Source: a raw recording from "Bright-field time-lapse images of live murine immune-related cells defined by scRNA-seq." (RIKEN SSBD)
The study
Single live mouse cells were filmed in bright field, then isolated by an automated cell picker and profiled by single-cell RNA sequencing, which gave each cell its type. One set covers three cell lines (T cell, leukemia, hematopoietic progenitor), apparently imaged as a mixture (inferred from the file name); another covers primary blood CD4+ T, CD8+ T and B cells.

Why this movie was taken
It is one of many recordings pairing a cell's appearance over time with its sequencing-defined type; this cell was assigned to the leukemia line. No treatment, stimulus or control is recorded; medium, temperature and substrate are unknown. Nikon Ti2-E inverted microscope, 20x objective, one focal plane, greyscale. There is no fluorescent marker: brightness is optical contrast and depends on focus. 30 frames, 1 min apart, 0 to 29 min; none dropped or averaged. The field is a 32 x 32 µm crop, enlarged 4x (bicubic) from 100 x 100 px to 0.08 µm per pixel, with one fixed contrast. The crop appears re-centred on the cell in each frame (inferred), so travel cannot be read and background objects may shift. Any other cell in view is of unknown type.

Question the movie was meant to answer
The record states no specific one; as a neutral guide, what do this cell's outline, surface and visible interior look like over 29 min, and do they change?

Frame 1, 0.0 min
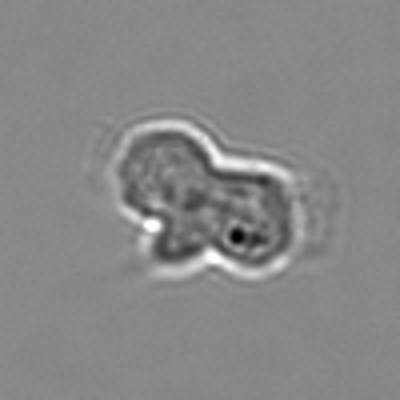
This leukemia-line cell is a mouse blood cell that normally lives in suspension. Its shape depends on a thin actomyosin cortex under the membrane. In other leukocytes, myosin tension pulls this cortex toward a sphere, while local actin assembly, or pressure pushing through a weakened patch of cortex, raises lobes and blebs. The recording follows that balance for 29 min without a stimulus, so that the cell's appearance can be matched to its transcriptome.

The cell is already far from round. It spans roughly 14 µm and carries two broad lobes and one smaller one, separated by indentations, which suggests that cortical tension or protrusion is uneven around its edge. The smooth, continuous margin and textured interior give no sign of rupture. One broad lobe holds a compact, strongly contrasting granule with a fainter neighbour, probably a lipid droplet, lysosome or dense vesicle; bright field cannot tell which. The nucleus has no clear border, so I cannot say which lobe contains it.

An actively deforming or migrating cell would explain this shape best. Late division, early apoptotic blebbing or two cells pressed together remain possible, although no dividing boundary is evident between the lobes. A single frame cannot show whether the lobes are moving.

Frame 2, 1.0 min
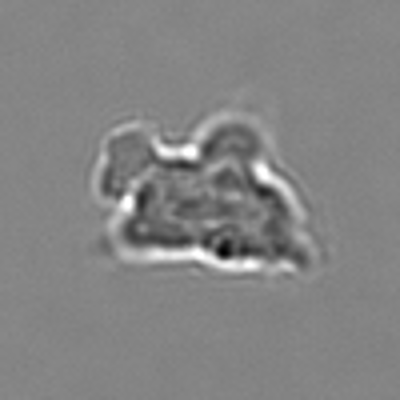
The cell has rebuilt its outline within one minute, so the lobes are dynamic, driven by a fast-changing cortex. The two broad lobes have given way to one wide body with a nearly straight margin on one side and two protrusions, each roughly 4-5 µm across, on the other. Both protrusions look smoother and less granular than the body, and a faint line crosses the base of the domed one.

Those features fit blebs: in other cells, pressure pushes membrane off the cortex within seconds, cytosol fills the bulge ahead of the organelles, and the old cortex can remain at its base. The paler, squarer protrusion could instead be a thin actin-driven sheet. With one-minute sampling and no actin marker, I cannot separate these, and rolling of the cell may add to the change.

The granule, probably the same one, now sits against the straight margin. Loss of the two-lobed form weakens the late-division and cell-pair readings; early apoptotic blebbing remains possible.

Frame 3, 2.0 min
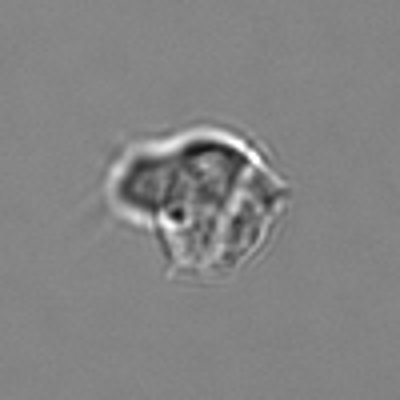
The cell has drawn in its two separate protrusions, reorganised into two different regions and started to travel. Faint fixed texture in the background slides as the crop follows the cell, and gives about 7 µm of displacement in this minute. The longest dimension falls from about 18 to 15 µm. One side is now a smooth, rounded lobe and arched back with strong edge contrast, as expected of a thick, steep margin. The opposite side is a faint-edged, angular apron crossed by ridges, probably a thinner, ruffled or folded sheet whose pointed corners may mark adhesion or membrane under tension.

The lobe trails, while the apron lies along one flank and reaches the forward corner. Actomyosin contraction on one side with actin-driven spreading on the other would produce this asymmetry; migrating T cells have the same layout, an actin-rich front and a uropod behind (PMC2808253). Passive drift could add to the displacement, and tilting could weaken one edge. Disappearance of the domed bulge fits bleb retraction, put at 1-2 min in other cells (PMC4632591), but it could have merged into the lobe. The granule, probably the same one, now lies where the lobe meets the apron, so the interior was rearranged or turned too. No fragments have separated.

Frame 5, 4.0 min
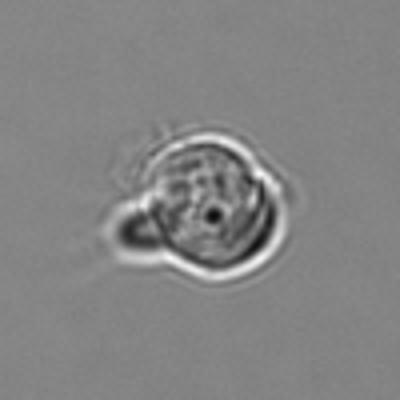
The cell has travelled and then stopped as it pulled most of its mass into a near-spherical body about 11 µm across with one narrow knob, so contraction now dominates over spreading. Between 2 and 3 min it moved almost 9 µm as a blunt body tapering toward the old lobe, which trailed; the angular apron was already gone. Between 3 and 4 min it moved only about 1 µm while the taper became a knob with a sharp neck. Such quick loss of the apron suits a transient, weakly attached sheet, although rolling could also hide it.

The knob is smooth, and a line crosses its base, as when a bleb leaves old cortex behind. Its place on the side that trailed instead favours a contractile rear, like the uropod of crawling leukocytes, though a bleb is not excluded. Opposite it, a smooth crescent lies between an inner arc and the outer margin, possibly a second, shallow bleb or a membrane fold. The granule, probably the same one, now lies deeper in the body. The margin stays intact, giving no evidence of apoptotic fragmentation.

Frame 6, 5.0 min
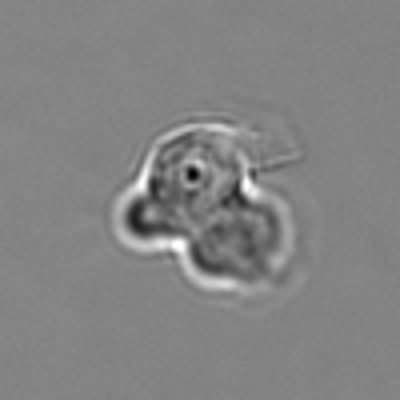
The cell has broken out of its rounded state within a minute: contraction at 4 min was a passing phase, and the cortex is again yielding in places. A broad lobe about 8 µm across now extends from the side where the smooth crescent lay, leaving the granule-bearing body pinched to a similar width. The crescent may therefore have been an early stage of this bulge, although rolling could have brought it into view. Unlike a fresh, clear bleb, the lobe is textured, so organelles or part of the nucleus have probably been pushed in through the wide waist. Its softer edge may mean that it lies out of focus.

The knob persists, but its base line has faded and its neck has widened, which suggests cytoplasm now passes freely into it. Beside the body, a very faint sheet carries a thin spike about 4 µm long, probably an actin-supported lamella with a fold, filopodium or retraction fibre. Pressure-driven bulging and thin-sheet spreading thus appear to coexist. All the lobes remain joined, so apoptotic fragmentation is still unsupported.

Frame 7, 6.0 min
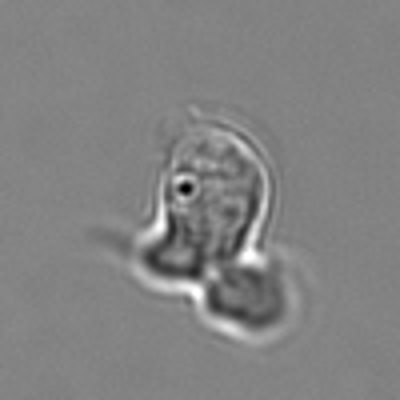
The cell has lengthened to about 18 µm, and its cortex is constricting the base of the broad lobe. The waist has narrowed from roughly 7 to 4.5 µm, while the lobe has shrunk to about 6 µm and lost much of its texture. Contraction has probably squeezed organelles back into the granule-bearing body, which is now a longer column, although defocus could also hide the lobe's contents.

The knob has broadened at its base into a blunt shoulder rather than retracting, so it is not behaving like a simple short-lived bleb. Both bulges sit at one end; the opposite end is rounded, finely edged and fringed by a thin curved line, probably a ruffle or the rim of a sheet. The earlier spike is gone, and a faint, blurred process now lies beside the knob.

This layout resembles a leukocyte with a thin front and contractile rear, but the cell has shifted about 5 µm sideways and toward the broad lobe, not toward the fringed end. The fringe is therefore not leading, and the lobe may be the leading bulge, although its own extension adds to the shift. The granule, now beside the flank, shows continued interior rearrangement or rolling. The narrowed lobe remains attached.

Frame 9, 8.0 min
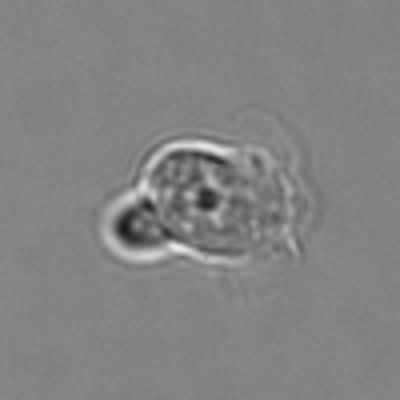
The cell runs through another round of contraction and spreading, the second clear one after that at 4-5 min, but this time without going far. By 7 min the constricted broad lobe was gone, leaving a compact body about 12 µm across and a single small knob. The lobe was probably reabsorbed or folded against the body, since no fragment is in view. A straight furrow ran about 7 µm into the body, probably a membrane fold or the old waist; its absence by 8 min argues against a division furrow.

By 8 min the cell has stretched to about 17 µm. A faint, ridged sheet fans out opposite the knob, probably an actin-driven lamella, while the knob has swollen only slightly, from about 3 to 3.5 µm without its bright rim. Yet the cell moved little more than 2 µm in each minute, and in the second it went toward the knob. Spreading has therefore not become forward movement, and this weakens the reading of sheet as front and knob as rear at this moment. The granule, probably the same one, is now central and blurred, so it has moved in depth or the cell has rolled.

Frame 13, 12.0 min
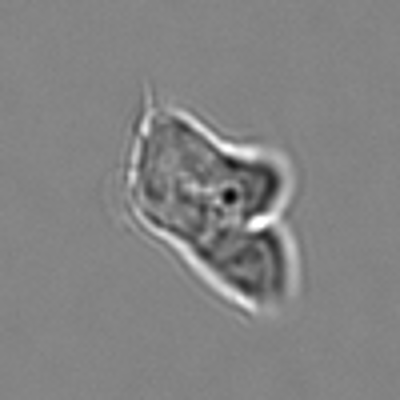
The cell slowly backs toward its knob side, tips or folds, and then sets off in a new direction. By 9 min the knob's neck had opened and its contents had become continuous with the body. From 8 to 11 min the cell moved about 3-4 µm per minute, mainly toward the side that bore the knob, so this end was not acting as a lasting rear. By 10 min the cell was a compact oval about 10 µm wide with a clearly smaller projected area, so it had probably tilted or grown taller. A dark, round, textured region about 5 µm across overlay one side of it. This region, more central at 11 min and gone by 12, is probably the knob seen through or against the body; a vacuole or the nucleus is less likely but not excluded.

At 11 min the cell was a spindle with a thin process at each tip, as if a sheet were folded or held taut between anchored corners. By 12 min it had jumped about 10 µm along the spindle's former axis, leaving a spike at its trailing corner, perhaps a retraction fibre. Two textured bulges meet at a deep cleft, opposite a straight edge; uneven cortical contraction probably made the cleft. The granule, now sharp, lies beside it.

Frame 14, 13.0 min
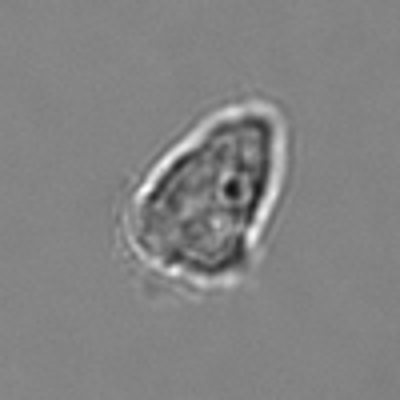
The cell has released its deep cleft and merged both bulges into one pear-shaped body, shortening by about 3 µm within a minute while travelling on by about 7 µm in the same direction as before. The indentation was therefore a passing local contraction or fold, which again argues against a division furrow. The granule, probably the same one, remains distinct and close to the flank, so it has stayed near the same depth. That favours real reshaping over tilting onto end, although rolling around an axis near the granule could still hide a bulge.

The straight edge and its spike have also gone, so any anchored or taut sheet there was probably withdrawn or folded in. The cell now has a smooth, strongly edged, tapering end and a broader, finely edged end with faint wisps just outside it. The tapering end trails and the wisped end leads, so the wisps are probably small ruffles at the front. A thin inner arc follows part of the broad end, perhaps a membrane fold or old cortex under a shallow bleb.

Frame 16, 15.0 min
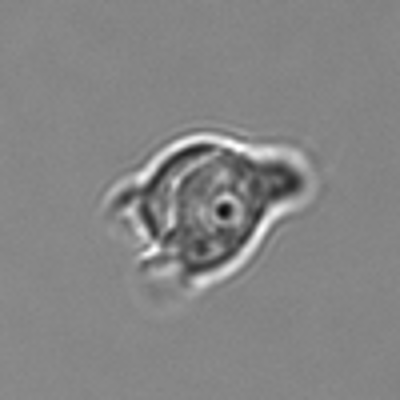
The cell is now running fast, with a rounded body, a knob at the rear and thin sheets at the front. It covered about 11 µm between 13 and 14 min and 13 µm in the next minute, both times away from the knob. The smooth, tapering end gave rise by 14 min to a knob 4-5 µm across, with sharp notches and an edge across its base. By 15 min the knob is narrower and its neck has flared open into the body. A similar sequence followed the knobs at 4 and 8 min. The cortex at this end probably constricts and then relaxes or is remodelled, letting cytoplasm pass.

The end with wisps at 13 min put out a thin process by 14 min, then two ridged projections and a faint apron, probably actin-driven ruffles. They lie on the advancing side, so over these three frames the layout matches a crawling leukocyte with a protrusive front and uropod, although drift in the medium could add to the speed.

A smooth crescent now lies outside a sharp inner arc along one flank, as before the bulge at 5 min. It could be a shallow bleb over old cortex, a fold or the nuclear edge. The granule stays sharp in the body, again favouring reshaping over tilting.

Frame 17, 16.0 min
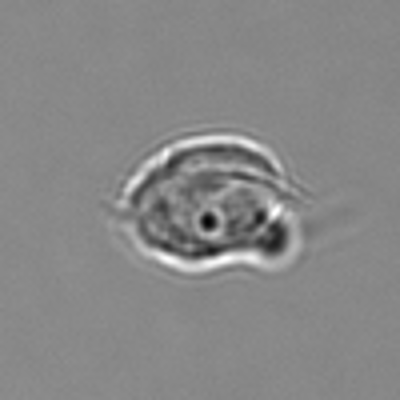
The cell makes its fastest step so far, about 14 µm in one minute, while withdrawing most of its thin front-like sheets, shortening from about 17 to 14 µm and probably turning within the plane. Knob, crescent and the sheet-bearing end have all shifted the same way around the body and kept their order, which suggests that one layout rotated rather than being rebuilt. The ridged projections have shrunk to a faint wisp, probably through actin disassembly or folding in, and the knob is smaller, about 3 µm, with a sharp notch on one side.

The crescent now follows the flank for about 10 µm without swelling into a lobe as at 5 min, so it does not reliably precede a bulge. Its inner arc appears to continue beyond the body as fine lines, which favours a membrane fold or sheet rim over the nuclear edge. Another faint process lies beside the knob. Because the knob is still on the trailing half, this is probably a retraction fibre. The wisp at the other end lies on the leading half, so thin processes at both ends need not mean that polarity is lost. The main granule remains sharp, arguing against much tilting.

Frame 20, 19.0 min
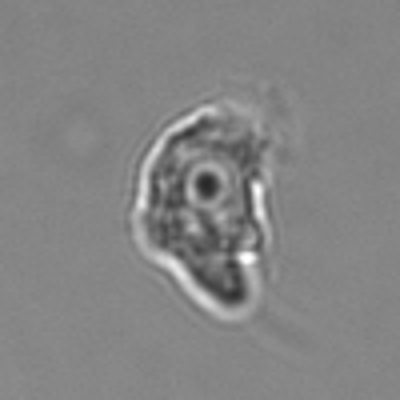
The cell turns sharply, by roughly 110 degrees, and slows from about 7 to under 3 µm per minute while going through another cycle of bulging, rounding and stretching. Its tail-like end survives throughout. At 17 min the flank under the smooth crescent had swollen into a broad lobe, separated from the tapering tail by a cleft. The crescent did therefore precede a bulge, and this flank lies toward the new heading, so the bulge may have helped set it.

By 18 min the lobe had merged into a round body about 10 µm wide, leaving the tail beyond a dark arc. By 19 min the arc has gone, the neck has opened and the cell is about 17 µm long. Contraction probably closed this neck and relaxation reopened it, as with earlier knobs.

The tail trails, almost directly so up to 18 min. Fine strands extend from its tip, probably retraction fibres, while ruffle-like wisps fringe the far end, as expected of a uropod and a protrusive front. Between 17 and 18 min the wisps shifted farther around the edge than the tail turned, suggesting a new protrusive site. The granule has broadened and blurred, so it has changed depth or the cell has tilted.

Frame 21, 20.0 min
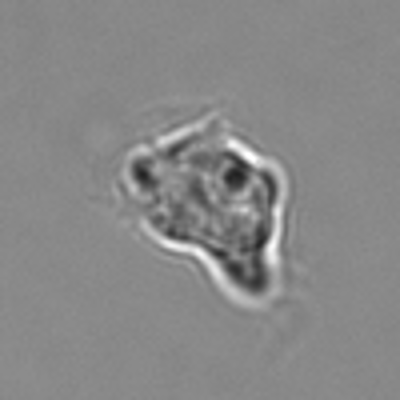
The cell keeps its tail while it reorganises the broad end, so the rear-like cortex is now more stable than the protrusive side. Over this minute the body has gone from a long half-moon to a kite about 13 µm across. The sharp notch beside the tail's base has smoothed out, consistent with the neck staying relaxed, and faint strands still trail from the tip.

The ruffle-like wisps on one flank have gone. The cell now bears a new rounded knob, about 3 µm wide, on the opposite shoulder, with faint fringes beside it and a thin arc beyond an angular corner. The protrusive site has therefore probably switched sides, as suspected at 17-18 min, although some tilting could contribute. The knob may be a small bleb or a curled sheet edge; its dark centre could be organelles or simply the optics of a small, steep bulge.

The granule has lost most of its wide halo and lies near the flank, so it has changed depth again.

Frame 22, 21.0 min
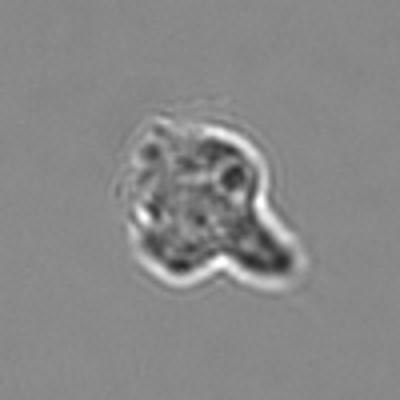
The cell is swelling along the flank between its tail and the shoulder that bore the new knob, while the tail persists. A rounded lobe now bulges there, meeting the tail at a sharp notch, but overall length has barely changed. Tail and knob region have swung apart while the granule kept nearly the same place in the body, so reshaping explains this better than rotation. Local cortical yielding under pressure, with tension holding the notch, is probable. The neck is still about 5-6 µm wide and textured contents reach into the tail, so the notch has not closed it off.

The rounded knob has given way to an irregular, faint-edged margin with small dark spots, a bright fold and thin outer rims. This favours a ruffling sheet over a simple bleb, although a bleb could have collapsed within the minute. After an almost stationary minute the cell has moved about 4 µm toward this ruffled side, with the tail behind. The movement supports a working front and rear, but it is slow.

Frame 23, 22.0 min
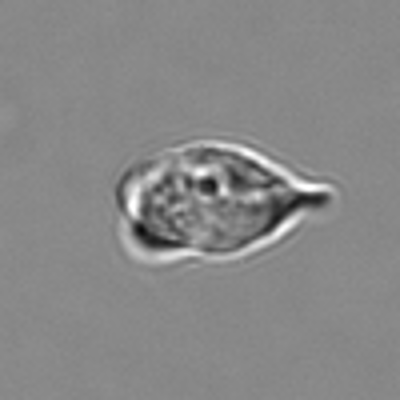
The cell has reversed: within one minute it moved about 12 µm toward the side that bore its tail, and became a smooth teardrop whose thin point now lies ahead. Most of the body has passed the place where the tail tip lay, and the tip itself has advanced about 15 µm, so it was not a fixed anchor. The point is under 2 µm wide, compared with 4-5 µm for the old tail, and shows no textured contents. It could be the tail drained of cytoplasm and carried forward, or a new leading process after the tail was absorbed; one-minute sampling cannot tell. It does not look like ordinary uropod retraction, in which the rear follows the body.

The notch beside the tail has opened out, and its lobe has probably merged into the body. If the point is the old tail, it and the granule have turned the same way around the body, so some in-plane rotation accompanies the reshaping. A detached cell swept passively would also move fast, so active reversal is probable rather than shown.

At the broad end, which now trails, a smooth cap outside a bright inner arc and an adjoining smooth bulge have replaced the ruffled margin. They may be shallow blebs or folded sheet. Organelle-like texture stays behind them, favouring blebs, but the underlying cortex is not visible.

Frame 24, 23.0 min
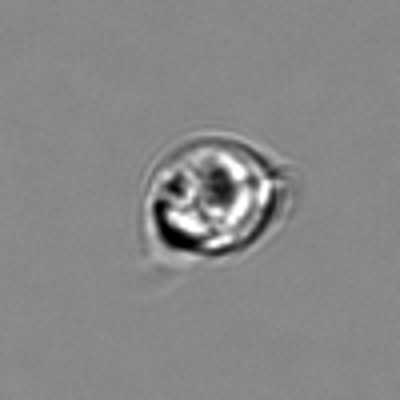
The cell has contracted or tipped into a near-sphere about 10 µm across, down from about 17 µm long, while moving another 7 µm in the new direction. Its thin leading point is gone from view and was probably withdrawn or folded in: a small notch with short, fine strands remains near its former base, still on the advancing side. Rounding has therefore not halted travel, as it nearly did at 4 min.

The cell's projected area has fallen by about a fifth, to its smallest so far, and its interior contrast has sharpened, so it is probably taller and more refractive, although a focus change would add to this. A dark interior region about 3 µm wide recalls the one at 10 min and could be the point or another protrusion lying over or under the body, so tilting remains possible; a smaller dark spot lies beside it, and the granule can no longer be identified securely.

A thick, dark crescent marks the flank of the earlier smooth bulge, on the trailing side, with a faint, blurred process beyond it, perhaps a retraction fibre or residual sheet. The margin remains continuous, with no separated fragments.

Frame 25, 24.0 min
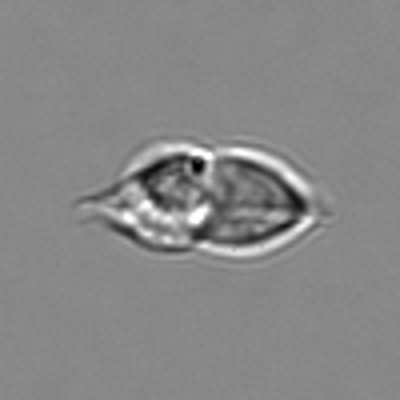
The cell has released its rounded state within a minute and stretched into a spindle about 20 µm long, including its thin tips. Its width falls only from about 10 to 8.5 µm, so it has either flattened or regained length that was hidden when it stood on end; the spread of area alone cannot separate these.

One end draws out into a forked taper, the other into a blunt point with a faint process. The fork extends from the formerly trailing half that bore the blurred process at 23 min, and the short point from the half with the strand-bearing notch, if the cell has turned by no more than about 60 degrees. The cell moved about 5 µm across the spindle's long axis, so neither tip led; polarity has probably lapsed or is turning, or the cell was carried sideways.

Shallow indentations face each other across the waist, probably a local cortical constriction. The half with the fork is granular, while the other is smoother with fine lengthwise lines, perhaps membrane folds. That unequal content and earlier passing clefts make division unlikely, though one frame cannot exclude it. The granule, probably the same one, is sharp again beside the waist.

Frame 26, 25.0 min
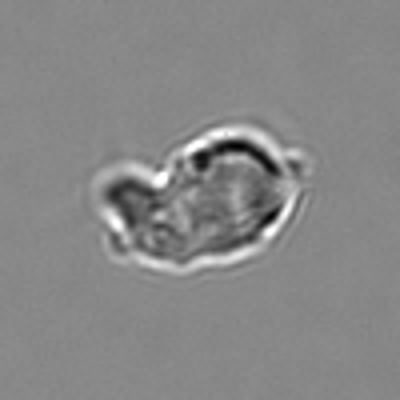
The cell has drawn in both pointed tips, rebuilt its constriction elsewhere and regained a front and rear, shortening from about 20 to 18 µm while moving about 8 µm. The fork has given way to a blunt lobe about 5 µm across, so that taper was a brief protrusion or taut membrane rather than a stable new tail. The lobe trails. Its broad, soft edge suggests that it is thick or lifted out of focus, perhaps filled by cytoplasm.

The sharp notch beside the lobe lies on the other side of the granule from the waist at 24 min, assuming it is the same granule. The earlier constriction therefore probably relaxed while the cortex tightened nearer the lobe, although granule movement or tilting could contribute. The textured interior runs through the wide neck, further weakening the division reading.

The formerly pointed opposite end is now round and leads, with a knob under 2 µm wide, possibly a small bleb or the curled remnant of its process. Another small fringe borders the trailing lobe. No broad sheet is visible at the leading end, so pressure-driven bulging may contribute to advance, or drift may add to it.

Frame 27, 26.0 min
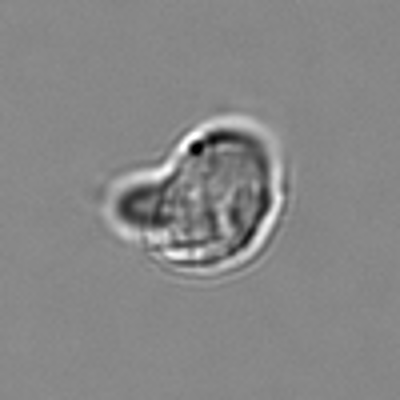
The cell has gathered most of its contents into a rounded body about 11-12 µm across and left a smooth knob behind it, while still moving about 11 µm in this minute. The blunt lobe probably became this knob, since it keeps its place relative to the granule and still trails. Its texture has faded and a dark edge now crosses its base, which suggests that cortical tension pushed organelles forward into the body, as a contractile rear would. A clear bleb over old cortex, or defocus of the knob's contents, could look similar.

The granule is compact and sharp against the flank, which favours reshaping over a large tilt. The sharp notch beside it has relaxed into a shallow bend, so the cortex there is no longer tightly pinched.

The small knob at the leading end has gone, probably drawn in or overtaken by the smooth, rounded front. Along the flank away from the granule, a smooth crescent has formed outside an inner line, with broken wisps where it meets the knob. This could be a shallow bleb or a folded sheet; earlier crescents did not always swell at once.

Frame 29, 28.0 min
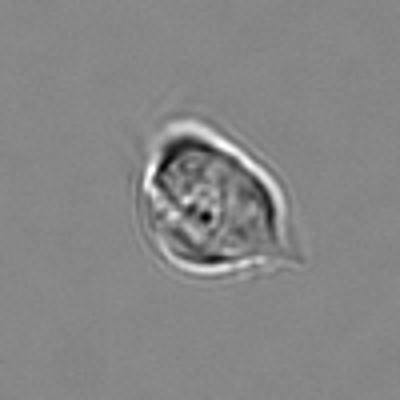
The cell keeps running, about 13 and then 9 µm in successive minutes, while it reabsorbs its trailing knob, bulges along the crescent-bearing flank and draws out a new point. By 27 min the knob was a shallow shoulder, still trailing, on an oval about 15 µm long. Beside it, a broad, granular lobe had replaced the crescent, which probably reflects local cortical yielding followed by organelles flowing in.

By 28 min the cell tapers away from that shoulder to a faint, thin tip 2-3 µm long, edged by fine wisps. The tip lies on the forward flank, so a small actin-supported process is more likely than a trailing fibre, though membrane held by an adhesion is possible. Faint strands outside the shoulder lie behind the cell and may be retraction fibres. A dark line runs about 4 µm inward from near the earlier notch between shoulder and lobe, probably a membrane fold or residual cortex rather than a division furrow.

The granule, probably the same one, left the flank for the interior and gained a wide halo before sharpening again. It therefore changed depth or the cell rolled, which could account for part of the reshaping.

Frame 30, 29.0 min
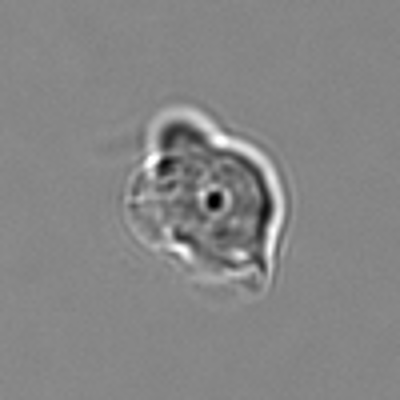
The cell is still moving, about 9 µm in this last minute, and constricts behind while spreading ahead as the recording ends. The trailing shoulder has become a smooth knob about 5 µm wide, pinched by notches on both sides, probably because cortical tension around its base holds back organelles while fluid cytoplasm enters.

Next to it, also toward the rear, the thick granular lobe has given way to a pale, fine-edged bulge crossed by a thin radial line. This looks like a thinner sheet with a fold, although a shallow bleb or tilting could look similar. The pointed tip is now a blunter corner on the advancing side, with a faint apron and folded ridges along the neighbouring flank, probably a ruffling lamella. The dark inward line has gone, supporting a passing fold over a division furrow. The granule is central with a stronger halo, so its depth has probably changed.

Over 29 min the cell remodelled continually without visibly dividing or shedding fragments, making sustained apoptotic fragmentation unlikely. It travelled roughly 190 µm along its path but ended only about 45 µm from its start, because its front and rear were rebuilt several times. The cause of those turns, and any leukemia-specific behaviour, remain unproven.

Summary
This leukemia-line cell behaves as a soft, pressurised body that moves in runs and pauses. Actomyosin tension probably rounds it and pinches off necks, while local cortical yielding raises lobes and actin assembly pushes out thin sheets. None of these molecules is labelled, so the mechanism is inferred from shape and movement.

The cell was lobed at 0 min and had rebuilt its outline by 1 min. Although the crop follows the cell, faint fixed texture behind it reveals the travel: about 190 µm of path in 29 min, averaging 6.7 µm per minute, but only 45 µm net. It ran at 1-3 min, slowed to about 3 µm per minute until 11 min, ran at about 11 µm per minute until 16 min, turned sharply and nearly stopped by 20 min. Between 21 and 22 min it reversed, moving 12 µm toward the side of its tail, then kept going at about 9-10 µm per minute to the end. During the sustained runs the knob or tail mostly trailed; at 8-10 min and 22 min the cell instead moved toward it. It was most compact at 10 and 23 min, and rounded with an attached knob or tail at 4, 7, 18 and 26 min. Tilting or rolling probably contributed to some changes.

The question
The movie answers the neutral question clearly for the outline and partly for surface and interior. The outline changes throughout, from lobes (0 min) to a column with a constricted lobe (6 min), a crescent-backed oval (16 min), a near-sphere (23 min) and a knobbed body (29 min). The surface alternates between smooth, steep margins and faint, ridged sheets, but blebs, folds and lamellae cannot be told apart securely. The interior stays granular, with one conspicuous granule in most frames, uncertain at 23 min; no nuclear border is clear. Division and fragmentation were not seen. The trigger and leukemia specificity cannot be judged: of the other cells examined from this set, two more leukemia-line cells and a progenitor-line cell also made steps of several micrometres, while a third leukemia-line cell moved little and a T-line cell almost stayed in place.

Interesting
1. The cell alternates runs with pauses and changes front. The speed is ordinary for immune cells, which can exceed 10 µm per minute (PMC11520405). In T cells, loss of a stable uropod gives bleb-based movement with frequent turning (PMC2808253), which may apply here. I am confident of the displacement and that the knob usually trails, but less sure that all of it is active crawling; slow flow of medium could add to it. Tracking neighbouring cells and beads, with myosin and RhoA reporters and a ROCK inhibitor, would test this.

2. Knobs often form with a tight neck or basal line, then open into the body (4-5, 8-9, 14-15 and 18-19 min). The neck may act as a cortical gate that holds back organelles until it relaxes or is remodelled. My confidence is moderate for the sequence and low for the mechanism. Membrane, F-actin and organelle labels would show whether old cortex lies at the base.

3. One compact granule, probably the same one, persists through most of the remodelling while changing position and focus. It may be a lipid droplet or lysosome; its identity is unknown. Lipid and lysosome dyes would identify it, and tracking it against the nucleus in three dimensions would separate internal flow from cell rolling.

